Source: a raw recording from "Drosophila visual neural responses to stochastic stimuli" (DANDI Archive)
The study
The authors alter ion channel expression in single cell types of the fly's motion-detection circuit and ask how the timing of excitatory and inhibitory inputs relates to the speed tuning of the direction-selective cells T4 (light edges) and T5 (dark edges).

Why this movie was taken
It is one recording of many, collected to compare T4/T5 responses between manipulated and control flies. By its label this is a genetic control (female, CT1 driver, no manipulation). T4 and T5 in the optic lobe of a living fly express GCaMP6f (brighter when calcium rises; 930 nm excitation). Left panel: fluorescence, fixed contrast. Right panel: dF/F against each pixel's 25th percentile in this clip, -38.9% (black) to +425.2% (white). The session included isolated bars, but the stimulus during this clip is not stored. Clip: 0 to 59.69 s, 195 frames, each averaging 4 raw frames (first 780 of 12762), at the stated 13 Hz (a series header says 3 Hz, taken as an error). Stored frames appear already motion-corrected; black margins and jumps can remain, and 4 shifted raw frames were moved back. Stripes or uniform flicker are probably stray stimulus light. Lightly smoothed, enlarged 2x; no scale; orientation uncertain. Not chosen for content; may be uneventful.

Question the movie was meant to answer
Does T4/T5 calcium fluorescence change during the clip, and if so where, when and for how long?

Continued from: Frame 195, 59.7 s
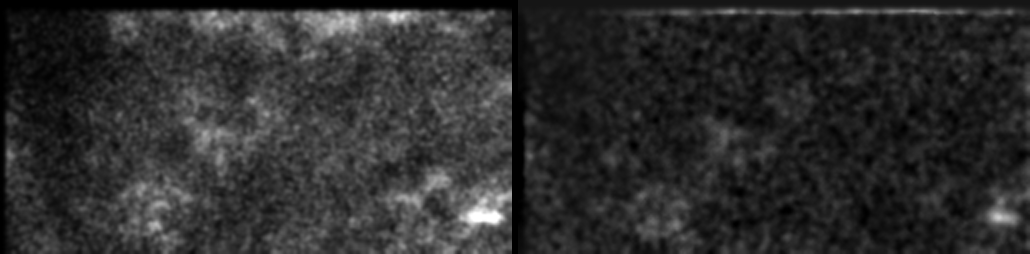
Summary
T4 and T5 dendrites compare excitation and inhibition arriving from neighbouring points in visual space. From other work, a preferred-direction edge depolarises the cell and opens calcium channels, and GCaMP6f reports the resulting calcium rise. Here most T4/T5 neurites were near rest between discrete responses. Groups active at the start faded by 3.4 s. Four sweeps then recruited neighbours in order, each taking about two seconds: from the neurites beside the dim tissue to the far side at 11.7–13.5 s and, weakly, at 23.7–25.5 s, and back from far to near at 33.2–35.4 s, the strongest, and 45.5–47.4 s. Other responses did not sweep: near neurites then far terminals lit up at 8.0–9.5 s and again at 56.6–58.5 s, and a near branched arbor was active in place from about 28 s. Neighbours recruited in turn, each clearing calcium behind the front, fit contrast edges crossing a retinotopic map.

The stimulus is not stored, but it probably drove this activity. Four other flies in the dataset (two with the same genotype label, one other control, one with the CT1 channel knocked down) show responses at similar clip times, and in all of them the activity near 33–35 s crosses the field in the same direction. A uniform background, probably stray display light, rose around the 11.7 and 33.2 s sweeps and fell around those at 23.7 and 45.5 s, so the sweeps probably follow light, dark, light and dark edges, and would be mainly T4, T5, T4 and T5.

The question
Yes, T4/T5 fluorescence changes, in discrete groups of neurites rather than across the whole population. Swept sites are active for about 0.3–1.5 s and lose half their signal in 0.2–0.4 s; the near arbor stays raised for several seconds, and from about 28 to 40 s in one long response. The 34.2 s frame shows strong lower-border groups, 46.8 s shows two active sites, and 59.7 s a remaining far-side spot; 3.4 and 43.7 s show near-baseline activity. Quiet periods differ in brightness only by a uniform offset, so resting calcium need not have changed. The movie answers where, when and how long clearly for the larger transients, but only partly for weak ones, because depth movement and noise can mimic them. It cannot identify the stimulus, separate T4 from T5 directly or measure speed tuning, because stimulus timing, layers and scale are missing.

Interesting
First, one branched arbor beside the dim tissue accounts for most of the lasting activity (about 9.8–16 s and 28–40 s). After the two brightening sweeps its signal halves in about 1.7–1.8 s, yet after the dimming sweep at 47.1 s in about 0.7 s, and swept terminals clear several times faster. It may receive sustained light-edge input, or clear a large calcium load slowly. I am confident of the persistence, not of its cause; brief flashes of both contrasts with simultaneous voltage and calcium imaging would separate these.

Second, a small group between the dim tissue and the upper border responds clearly around the dimming sweeps (23.7–26.5 and 47.4–51.1 s) and only weakly around the brightening ones. It may be a T5-dominated site. Two dimming episodes are few; repeated light and dark edges would test it.

Third, upper and lower tracks cross mid-neuropil with lags of up to 0.4 s: the lower leads when the sweep runs far to near, the upper when it runs near to far. That reversal suggests slightly offset receptive fields rather than a fixed delay, but the lags are close to the 0.3 s sampling; faster imaging with a layer marker is needed.

Upper-border neurites are bright at rest and rise by at most about 45%, against several-fold elsewhere. They may prefer a direction or place not stimulated; a calcium-insensitive second marker would also control for depth movement.

